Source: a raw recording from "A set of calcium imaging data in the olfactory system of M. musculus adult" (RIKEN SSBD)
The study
In vivo two-photon GCaMP imaging at several stages of the adult mouse olfactory system (sensory neuron cell bodies, their axon terminals in glomeruli, mitral/tufted cells), comparing activity during nasal airflow and during odors at several dilutions.

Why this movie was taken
It is one odor trial of the collection, not selected for what it shows, so it may be uneventful. A tracheotomized mouse expresses GCaMP3 (brighter when calcium rises) in mitral/tufted cells of the olfactory bulb; that these are dendrites in glomeruli is inferred. Odor: cineol 1:100 (dilution inferred from the file name), with artificial sniffing, one cycle per 0.6 s (inferred). Both panels show the same 509 x 509 µm field, 1.99 µm per pixel. Left: fluorescence, gray. Right: dF/F against the mean of 48-53 s; black no change, red +30%, yellow +80%, white +150% or more, blue -25%, cyan -50%. 88 frames, 0.429 s apart, cover 39.9 to 77.3 s of an 81 s recording. Stimulus times are not recorded; onset near 55 s is inferred from other trials. Frames are a 3-frame running mean, dF/F is blurred by 4 µm, and detector offset, motion and bleaching are uncorrected. Single sniffs cannot be resolved; fast flicker or banding may be aliasing.

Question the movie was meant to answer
Does mitral/tufted cell fluorescence change around the inferred odor time, and if so where, in which direction and for how long?

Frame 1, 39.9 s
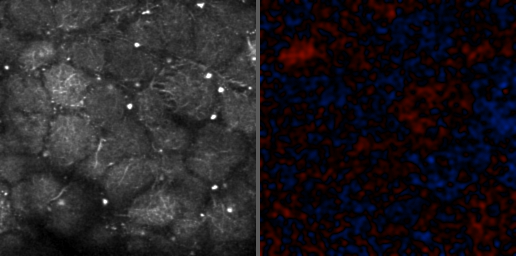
The mitral and tufted cells, the output neurons of the olfactory bulb, each send an apical dendrite into a glomerulus, where it branches into a tuft. The GCaMP3 signal fits such tufts: fine branched processes fill rounded territories roughly 80-100 µm across, separated by darker borders. From other work, each glomerulus collects axons from sensory neurons expressing one odorant receptor. Those axons release glutamate, which excites the tufts directly and through external tufted cells, while periglomerular and short-axon cells provide inhibition. Calcium in a tuft therefore reports the balance of drive and inhibition in one receptor channel. Airflow alone can also drive some sensory neurons, so artificial sniffing may set an ongoing rhythm before any odor. Cineol will test which channels rise above that background, and which are suppressed.

About 15 s before the inferred odor onset, the network is near baseline but not uniform. One glomerulus in the upper left is modestly above its later 48-53 s level, a central one is faintly above, and tissue toward the right edge is slightly below. Because these patches are about glomerulus-sized, they probably reflect spontaneous or airflow-linked activity shared within a tuft population, although drift or slight motion could contribute. Brighter resting tufts may simply hold more GCaMP3 rather than be more active.

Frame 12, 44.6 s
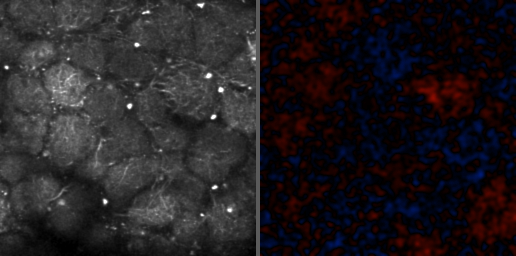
The mitral and tufted cells are still in their pre-odor state, with weak activity that moves from one glomerulus to another. The upper-left tuft that stood about 10% above baseline loses half of that rise within about 1 s. A left-edge glomerulus is then raised for roughly 3 s, and the tufts near the lower-right edge rise, settle and are rising again by 44.6 s. The large glomerulus with coarse branches, right of center, is slightly raised around 41-42 s, falls back and brightens again at the end, while the glomerulus below it sits slightly under baseline.

Because these territories change at different times and some reverse, slow drift or bleaching is now a weaker explanation. Each tuft population probably shares input from its own sensory axons and external tufted cells, so its dendrites fluctuate together but separately from neighboring channels. Airflow could supply part of that drive, and a faint rise of about 2% across most of the field near 42 s would fit such a shared input, although sniff aliasing and small motion remain possible. Averaged over a glomerulus, all changes stay at or below about 10%, setting the background an odor response must exceed.

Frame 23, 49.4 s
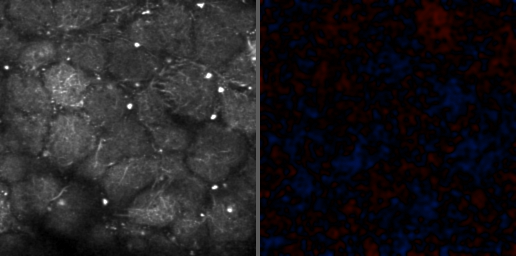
The mitral and tufted cells continue their weak, glomerulus-by-glomerulus fluctuations, with no sign yet of an odor response. Tufts in the large coarse-branched glomerulus stay raised, with a dip, for about 2 s, then return to near baseline by 47.6 s. The glomerulus below them goes from slightly under baseline to slightly over it within 1 s, at 45.5 s, when several separate glomeruli are also modestly raised, and is slightly under again by 49.4 s. A new weak rise then appears in a glomerulus near the top edge.

The brief overlap at 45.5 s could reflect shared airflow drive or lateral circuits, but sniff aliasing could also produce it. The falls within about 1 s suggest that calcium entry stops and the dendrites clear it quickly, though frame averaging and GCaMP3 kinetics blur the true speed. The quieter map after 48 s is not evidence of calming, because those frames help define the baseline.

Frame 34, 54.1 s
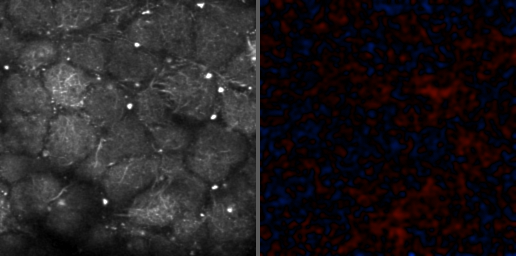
The mitral and tufted cells keep producing weak, brief changes in separate glomeruli, still with no clear odor response. Tufts in the bright lower glomerulus rise at 50.2 s, dip slightly by 51.1 s and rise again from 53.2 s. A small upper-left glomerulus and one in the upper center each go from slightly above baseline to slightly below within about 1-2 s. Such reversals argue against bleaching, and probably reflect changing excitation and inhibition within each channel, although sniff aliasing or motion could contribute.

By 54.1 s, tufts in the coarse-branched glomerulus, the glomerulus below it and the bright lower one are all modestly raised. This could be the first sign of cineol, since the odor timing is only inferred. More likely it is ongoing activity, because the first two rose similarly around 45 s and the amplitude is no greater. A sustained or much larger rise would be needed to tell these apart.

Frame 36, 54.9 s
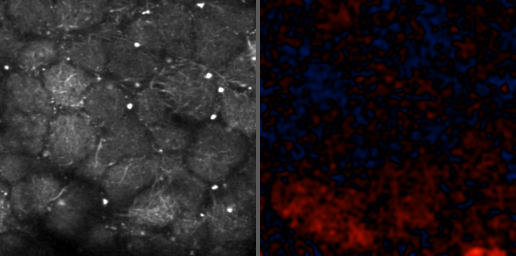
Mitral and tufted cells in the lowest part of the field have begun a stronger, coordinated calcium rise, the first good candidate for a cineol response. Between 54.5 and 54.9 s, tufts in one lower-left glomerulus and the dim tissue below it go from baseline to about 8-15%, and a glomerulus cut by the bottom edge, toward the right, rises most, to about 30%. Receptor channels sensitive to cineol probably now receive sensory glutamate, amplified by external tufted cells. All the rising tufts lie in the rows that a top-to-bottom scan reaches last, so they may simply be the first ones sampled after the odor arrived, rather than the first to respond. Frame averaging dilutes the onset and hides its full size.

The bright lower glomerulus stays only modestly raised, as it was one frame earlier, while the coarse-branched one returns to baseline, which supports reading its earlier rise as ongoing activity. Tufts in the bright upper-left glomerulus dip slightly, possibly from early inhibition, but such dips also occurred before. The rise's spatial selectivity argues against a field-wide brightness change, though motion is not excluded; persistence will be the test.

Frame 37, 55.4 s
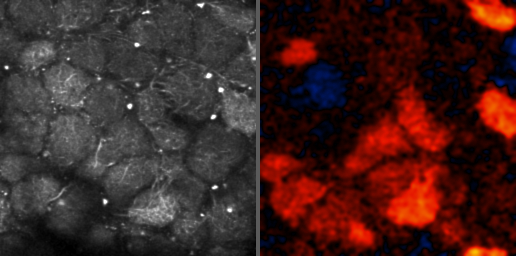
Cineol now very probably drives a distinct set of mitral and tufted channels: within one frame, tufts at the top-right corner and right edge go from near baseline to roughly 40%. The bright lower glomerulus reaches a similar level, its signal continuing into processes that leave its upper side, probably dendrites carrying the same calcium rise, and the glomerulus at the bottom edge reaches about 60%. Several central and left-side glomeruli and a small upper-left one rise more moderately, to about 20-25%. Sharp glomerular borders and unresponsive neighbors, including the coarse-branched glomerulus, fit receptor-specific input rather than motion.

Tufts in the bright upper-left glomerulus fall further, now as one coherent territory, and tissue at the right edge above the strong responder begins to dip. Lateral inhibition through short-axon and periglomerular cells is plausible, as is loss of airflow-driven excitation.

The one-frame lead of the lower field is probably mostly scan order, because the lower lines were acquired later and could catch an odor arriving mid-frame. The lower-left tufts still led the bright lower glomerulus at similar height, so a real latency difference shorter than one frame remains likely.

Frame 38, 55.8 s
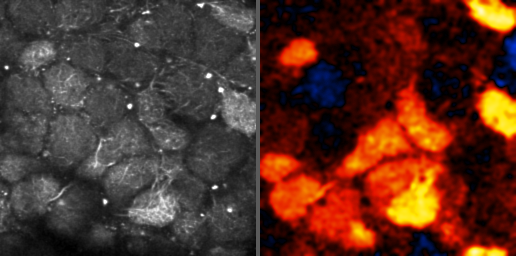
Cineol's excitation of the responding mitral and tufted channels is growing steeply, with the tufts raised at 55.4 s climbing further together. Tufts in the bright lower glomerulus and those at the right edge and top-right corner reach about 80-90%, the bottom-edge glomerulus about 110%, and the central and lower-left ones roughly 35-65%. The grading probably reflects different receptor sensitivities to cineol, although resting GCaMP3 brightness also affects dF/F. Because the field appears to cross onset within one scan, frame averaging probably turns a sharper rise into this ramp, and the order in which tufts first brightened says little about which channels are most sensitive.

Coarse processes above the bright lower glomerulus and a thick one beside the lower-left glomerulus brighten with their tufts, suggesting that calcium also rises in the dendrites outside them. The upper-left tuft stays suppressed but does not deepen as excitation grows, whereas tissue at the right edge, just above the strong responder there, falls further, past -10%. Upper-left inhibition may have saturated, or its airflow-driven activity may already be gone. The coarse-branched glomerulus remains near baseline.

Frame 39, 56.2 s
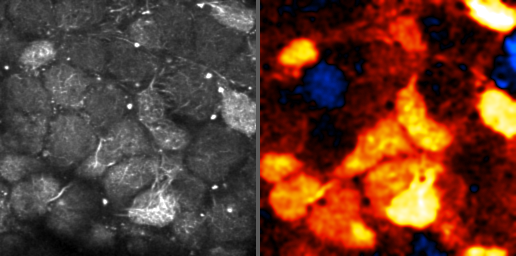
Cineol's excitation of the mitral and tufted tufts is still climbing, and one channel is clearly slower than the rest: a glomerulus in the upper center goes from about 17% to 37%. It began to brighten with the others but is rising roughly 0.3 s behind responders at a similar scan height. Its sensory axons may be less sensitive to cineol, or external tufted cells may need longer to bring it to threshold. The strongest tufts, at the top-right corner, right edge, bottom edge and in the bright lower glomerulus, exceed 100%, and the central ones reach about 65-75%. The dim tissue below the lower-left glomeruli gains little, so channels are diverging in time course. A process rising from the central glomerulus brightens with its tuft.

Suppression deepens at the right edge, where tissue between the two strong responders falls to about -20 to -25%. Its position fits short-range lateral inhibition growing with neighboring activity, but the upper-left tuft, far from the strongest responders, also deepens, to about -11%, so distance alone does not explain who is suppressed. Lost drive remains possible: in other mice, suppressed mitral and tufted calcium usually came with reduced glutamate input (PMC8059884).

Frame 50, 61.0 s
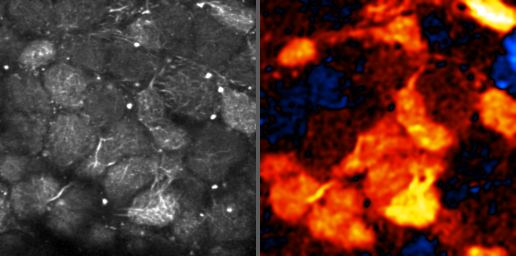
Cineol's excitation of the mitral and tufted tufts has passed its peak, around 56-57 s, and now declines slowly at channel-specific rates. Right-edge tufts fall most, from above 100% to roughly 50-55%, and the bright lower glomerulus to about 85%. The top-right corner stays above 120%, while the upper-center channel holds its level. Uneven decay argues against bleaching and probably reflects adaptation of sensory neurons, presynaptic inhibition of their terminals and local circuits; whether odor is still present is unknown. The decline takes seconds, longer than GCaMP3 decay alone, so calcium entry probably continues. The thick process beside the lower-left glomerulus stays bright as its tuft fades.

A small glomerulus beside the bright lower one behaves differently: it joins the first rise at about 30%, climbs again to a separate peak of about 55% at 58.4-58.8 s, then falls to about 20%. The coarse-branched glomerulus, silent at onset, develops a weak rise of about 15% by 58.8 s, perhaps through slow recruitment.

Suppression reorganizes too: the upper-left tuft recovers almost to baseline by 58.8 s and dips again, its left neighbor falls faintly below baseline, and a small territory at the bottom edge, below the bright lower glomerulus, settles at about -10%. The large glomerulus below the right-edge responder returns from a faint rise to baseline, while right-edge suppression persists.

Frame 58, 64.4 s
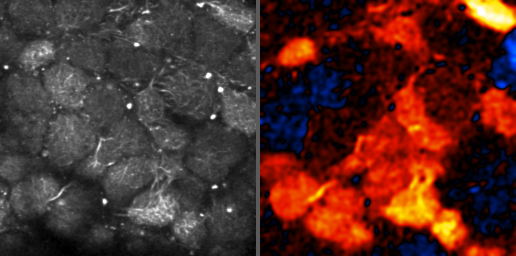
Cineol's mitral and tufted response is dividing further: most responding channels weaken while one late channel reactivates strongly. Tufts in the small glomerulus beside the bright lower one, down to about 20% at 61.4 s, rise again from 61.8 s, pause near 38% and reach roughly 75% by 64.4 s. Its fine branches brighten while its bright neighbor fades, from about 85% to about 65%, which argues against motion or signal spread. Separate peaks suggest intermittent bursting, perhaps by external tufted cells escaping inhibition, rather than simply slow recruitment; spontaneous activity is also possible.

The upper part of the elongated central glomerulus and the upper-center tuft drop together between 61.4 and 62.3 s, from about 56% and 40% to about 40% and 25%, then level off, while the lower part fades gradually and the broad central glomerulus barely changes. A shared loss of sensory drive could explain the paired step, but the top-right corner stays above 110% and the small upper-left responder largely holds, so uniform odor removal does not fit easily.

Suppression in the left neighbor of the upper-left tuft becomes more continuous, and the right-edge suppression persists. Inhibition, or lost airflow drive, therefore outlasts the excitatory peak.

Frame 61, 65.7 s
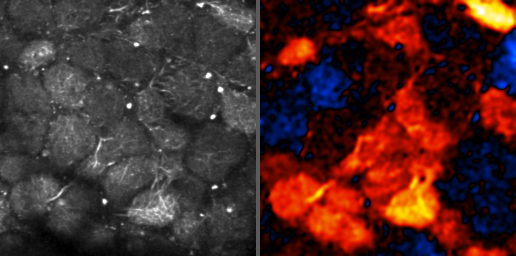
The late burst in the small glomerulus beside the bright lower one ends: its mitral and tufted tufts stay above 70% until 64.8 s, then fall to about 50% at 65.3 s and roughly 25% by 65.7 s. This second fall supports intermittent bursting over slow recruitment. A drop this fast suggests that calcium entry largely stops, perhaps as external tufted cells fall silent or periglomerular inhibition returns. The bright lower glomerulus stays near 70%, so its drive continues independently, while the central tufts fade only slightly.

Suppression strengthens meanwhile. The upper-left tuft, only patchily below baseline at 64.4 s, becomes one coherent suppressed territory by 65.3 s, at just over -10%, so its earlier recovery was temporary. The large glomerulus below the right-edge responder and the tissue beneath it also sink a few percent under baseline. Renewed inhibition or weaker airflow drive could explain both, though focus drift or bleaching could contribute to the weak, broad decline on the right.

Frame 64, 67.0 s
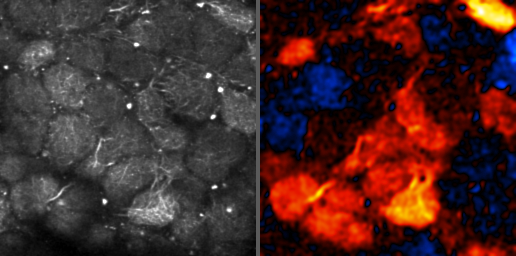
Cineol's mitral and tufted response keeps waning unevenly, with late or early-fading channels closing first. The small glomerulus beside the bright lower one falls from about 25% to about 10% by 67.0 s, completing the end of its burst. Right-edge tufts and the upper-center channel slip to just under 20%. Tufts in the central glomeruli, the bright lower one and the top-right corner change little, so each channel probably follows its own balance of remaining sensory drive, adaptation and inhibition. The upper-center channel's weaker hold fits a less sensitive input, though its low resting brightness makes small changes uncertain.

The upper-left suppression persists, and a weak dip becomes more continuous in the dim glomerulus just right of the upper-center one, possibly from lateral inhibition or reduced airflow drive. Meanwhile the large glomerulus below the right-edge responder becomes patchier and closer to baseline. This partial reversal weakens bleaching as the explanation for its earlier decline, but not focus drift.

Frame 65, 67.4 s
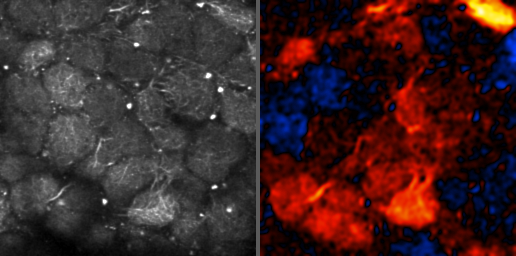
Cineol's excitation of the mitral and tufted channels drops in a second, nearly synchronous step, within one frame. Right-edge tufts fall from about 18% to baseline; the broad glomerulus left of center and the lower half of the elongated central one lose about half their signal. The bright lower glomerulus, its emerging dendrites, the thick process and the lower-left tufts each lose roughly a quarter to a third. Because each frame averages three, the underlying drop is probably sharper. Sensory drive shared by these channels may be ending, perhaps at odor offset, or a circuit-wide burst may be terminating.

Tufts near the top of the field, at the top-right corner, in the small upper-left responder and in the upper center, fall least. They are scanned first in each frame, so an input that stopped mid-frame would reach their record about one frame later; stronger receptors need not be the reason. The upper half of the elongated central glomerulus also fades less than its lower half. The coarse-branched glomerulus does not dim, which argues against a field-wide loss of brightness. Suppression persists on the left, while the tissue above the right-edge responder has begun to recover, from about -20% to -15%.

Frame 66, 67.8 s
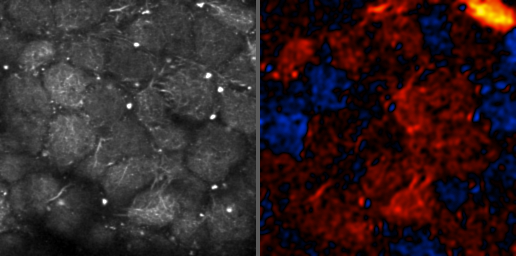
The mitral and tufted channels that still carried cineol's response in the lower field are now shutting down, continuing the step seen at 67.4 s. Tufts in the bright lower glomerulus fall from about 40% to about 16%. Their emerging dendrites and the thick process beside the lower-left glomerulus dim with them, so calcium is falling along the dendrites too. The lower-left tufts drop below 10%. Three-frame averaging probably spreads one sharper loss of drive across these frames; odor offset or a shared circuit shutdown could cause it.

The top-right corner falls too, from about 85% to 65%, and keeps the largest share of its signal, as expected for the strongest response in the rows scanned first. The coarse-branched glomerulus and the one below it rise weakly, and a glomerulus just right of the small upper-left responder reaches about 10% after staying near baseline while the odor response lasted, perhaps on release from inhibition. Suppression persists on the left, and the right-edge responder itself slips under baseline while the suppressed tissue above it keeps recovering. Paired rises and dips beside bright specks and a bent process indicate slight motion, under about 1 µm, too small to explain whole tufts dimming.

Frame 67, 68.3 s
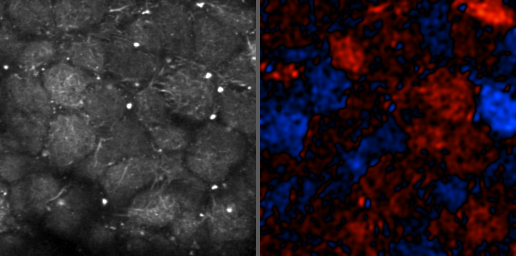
Cineol's shared excitation of the mitral and tufted cells is now collapsing in every channel. Top-right corner tufts fall from about 65% to 30% within one frame. The bright lower glomerulus and its emerging dendrites reach baseline, and the small upper-left responder drops slightly below it. The corner's brief persistence therefore fits scan order and the tail of its large signal better than independent drive. Odor offset, ending sensory glutamate release, now explains the shutdown better than separate local bursts ending, though its timing is unrecorded.

Two kinds of dip now separate at the right edge. The tissue suppressed during the odor recovers to within about 6% of baseline as its excited neighbors quiet, which fits lateral inhibition or another odor-locked loss of drive. The responder below it, beside the coarse-branched glomerulus, instead sinks as a whole to about -20%: an undershoot. On the left, suppression persists, and the broad glomerulus left of center dips weakly. Lingering inhibition or adapted airflow responses could hold these cells down.

The glomerulus just right of the small upper-left responder rises to about 17%, now above any earlier level there, and the coarse-branched tuft and the lower half of the elongated central glomerulus reach about 12%. Release from inhibition is plausible; juxtaglomerular neurons that fire at odor offset are known (PMC3578271).

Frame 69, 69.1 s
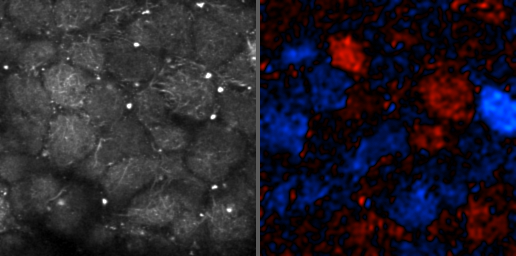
Mitral and tufted cells in former cineol channels are now passing below baseline, so the response ends in an undershoot. The bright lower glomerulus, at baseline at 68.3 s, sinks as a whole to about -12% by 69.1 s. The small upper-left responder also reaches about -13%, the broad glomerulus left of center about -8%, and the lower-left tufts show a weaker, patchy dip. Top-right corner tufts fall to about 10%, a patchy remnant. Sensory neurons adapted by cineol may now respond less to airflow; lingering inhibition or calcium-activated potassium currents could also hold the cells below their pre-odor activity.

The right-edge responder shows the deepest undershoot, about -25%, whereas the tissue above it that was suppressed during the odor is back at baseline. Odor-time suppression and post-odor undershoot therefore occur in different channels and probably have different causes. The large glomerulus below that responder also slips from weakly raised to slightly under baseline. The coarse-branched tuft and the lower half of the elongated central glomerulus stay near 10%, and the one beside the small upper-left responder levels off just above 20%, which argues against bleaching alone.

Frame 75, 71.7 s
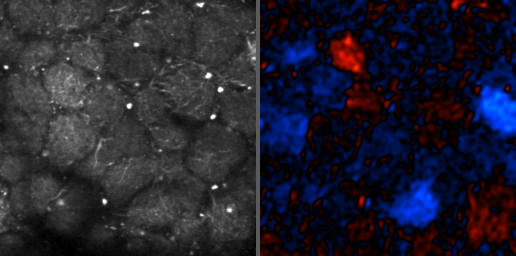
Cineol's aftermath is now channel-specific: the undershoot deepens in one former responder and stays small or absent in others. Mitral and tufted tufts in the bright lower glomerulus sink from about -12% to roughly -20% by 70.9 s and stay there, along with the dendrites leaving its upper side. The small upper-left responder remains near -15%. The broad glomerulus left of center stays weakly dipped, near -7%, while the lower-left tufts return to baseline. The top-right corner, an equally strong responder, settles near baseline without a clear undershoot, so response size alone does not set it. Adapted sensory input or slow potassium currents remain plausible.

The coarse-branched tuft and the lower half of the elongated central glomerulus subside by about 70.9 s, so their rise after excitation collapsed lasted only 2-3 s, as a brief release from inhibition would. The tuft beside the small upper-left responder stays near 20%, and lower-right tufts stay weakly raised, as they were before odor. The right-edge undershoot persists beyond -25%, and suppression in the upper-left tuft and its left neighbor changes little, so recovery follows no common clock.

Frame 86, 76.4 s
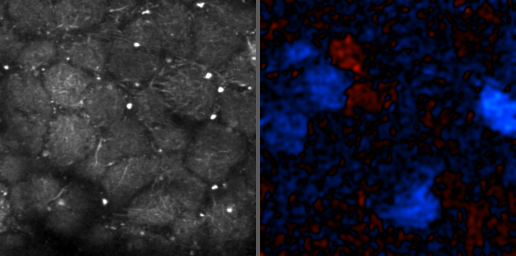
Cineol's aftermath has become a slow, stable pattern with one clear change: the mitral and tufted tufts in the bright upper-left glomerulus are becoming more suppressed. Their dip, near -8% at 71.7 s and slightly shallower just after, reaches about -12% by 73.4 s and roughly -15% by 76.0-76.4 s. Because this channel was never clearly excited by cineol, its own post-response fatigue is an unlikely cause; fluctuating inhibition or airflow drive fits better.

The bright lower glomerulus stays at about -17 to -20%, the small upper-left responder near -15%, and the right-edge tuft at about -25%, some 8 s after excitation collapsed. Such persistence points to slow inhibition or altered sensory input rather than GCaMP3 decay, though focus drift could contribute. The tuft beside the small upper-left responder declines from about 20% to about 10%, while its lower neighbor stays weakly raised, directly against the suppressed tuft. A faint, widespread dip around 74.3-74.7 s partly reverses, so bleaching does not explain it; shared airflow drive, aliasing or motion could.

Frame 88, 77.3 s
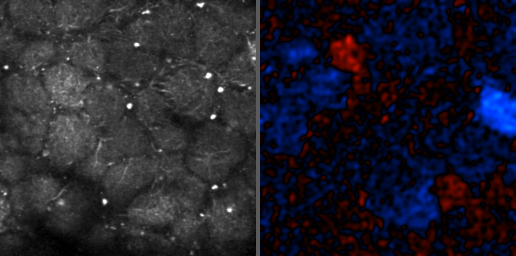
Mitral and tufted cells in several suppressed channels begin to recover together as the recording closes. The undershoot in the bright lower glomerulus eases from about -17% to roughly -10% within 1 s, and the dips in the upper-left tuft and its left neighbor become weaker and patchier. Reversal at this speed argues against bleaching and suggests that part of the suppression was active inhibition or reduced airflow drive, though sniff aliasing or a small focus shift could contribute.

A dim glomerulus to the right of the bright lower one, just above the one that burst late, rises to about 10%, possibly released from inhibition or spontaneously active; the late burster itself stays at baseline. The raised tuft beside the small upper-left responder strengthens slightly while its lower neighbor fades, so the recovery is not a uniform brightening.

The right-edge tuft stays at about -26%. Cineol therefore probably excited selected channels for about 12-13 s, while the undershoot in some of them lasted until the end.

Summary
Mitral and tufted cells send dendritic tufts into glomeruli, each receiving input from one type of odorant receptor, so tuft GCaMP3 reports the balance of excitation and inhibition in that channel. Until about 54 s, separate glomeruli fluctuated weakly, at or below about 10%.

A selected set of glomeruli then brightened almost together. The lower field appeared one frame ahead at 54.9 s, but this is mostly scan order: in another trial of the same field the boundary between early and late tufts fell elsewhere. The upper-center glomerulus was genuinely slower, by about 0.3 s. The strongest tufts exceeded 100% by 56-57 s, while an upper-left tuft and tissue above the right-edge responder were suppressed from about 55.4 s. Responses declined at different rates, and one small glomerulus peaked repeatedly. Excitation collapsed between 67.4 and 68.3 s, probably at odor offset. The right-edge suppression then lifted, several former responders undershot, and one previously unresponsive glomerulus rose.

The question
Fluorescence clearly changes around the inferred odor time. Excitation begins near 55 s, is distinct at 55.4 s and lasts about 12-13 s. It appears at the top-right corner, right edge and bottom edge, and in upper-left, upper-center, central, lower-left and lower glomeruli. Decreases during excitation reach about -10% in the upper-left tuft and a bottom-edge territory, more weakly the upper-left tuft's left neighbor, and -20 to -25% in tissue above the right-edge responder. After 68.3 s, undershoots appear in the right-edge, bright lower, small upper-left and broad central responders; the first three last to 77.3 s.

Two other cineol trials of this field show nearly the same responders, suppressed territories, onset and offset within about one frame. This makes spontaneous activity or motion an untenable explanation for the main response. Valve times and a blank-odor control are still missing, so a response to the valve or carrier flow is not excluded.

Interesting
1. The right-edge responder faded early, then sank to about -26% until the end, while the equally strong top-right corner returned near baseline; both other trials repeat this. It could mean channel-specific adaptation of airflow-driven sensory input, or slow inhibition. In other mice, suppressed mitral and tufted calcium usually accompanied reduced glutamate input (PMC8059884), which favors the first. I am confident of the difference but not its cause. Imaging sensory terminals and tufts together, with airflow on and off, would test this.

2. The small glomerulus beside the bright lower one rose with the others to about 30%, peaked at about 55% near 58.5 s and again at about 75% near 64.5 s. In the other trials it also peaked near 58 s, but the later peak was about 50% in one and absent in the other. The link to the odor period is therefore good, while the variable timing fits bursting, perhaps of external tufted cells as inhibition wanes. Local GABA receptor block would help.

3. The glomerulus right of the small upper-left responder stayed within about 3% of baseline before and during the odor, rose to about 20% by 68.7 s, and decayed slowly to 10-14%. The same rise follows the collapse in both other trials, so I am now fairly confident that it is an offset response; offset-responding neurons are known in this layer (PMC3578271). Release from inhibition is one possible cause, although no dip preceded it. Varying odor duration would confirm that it follows offset.

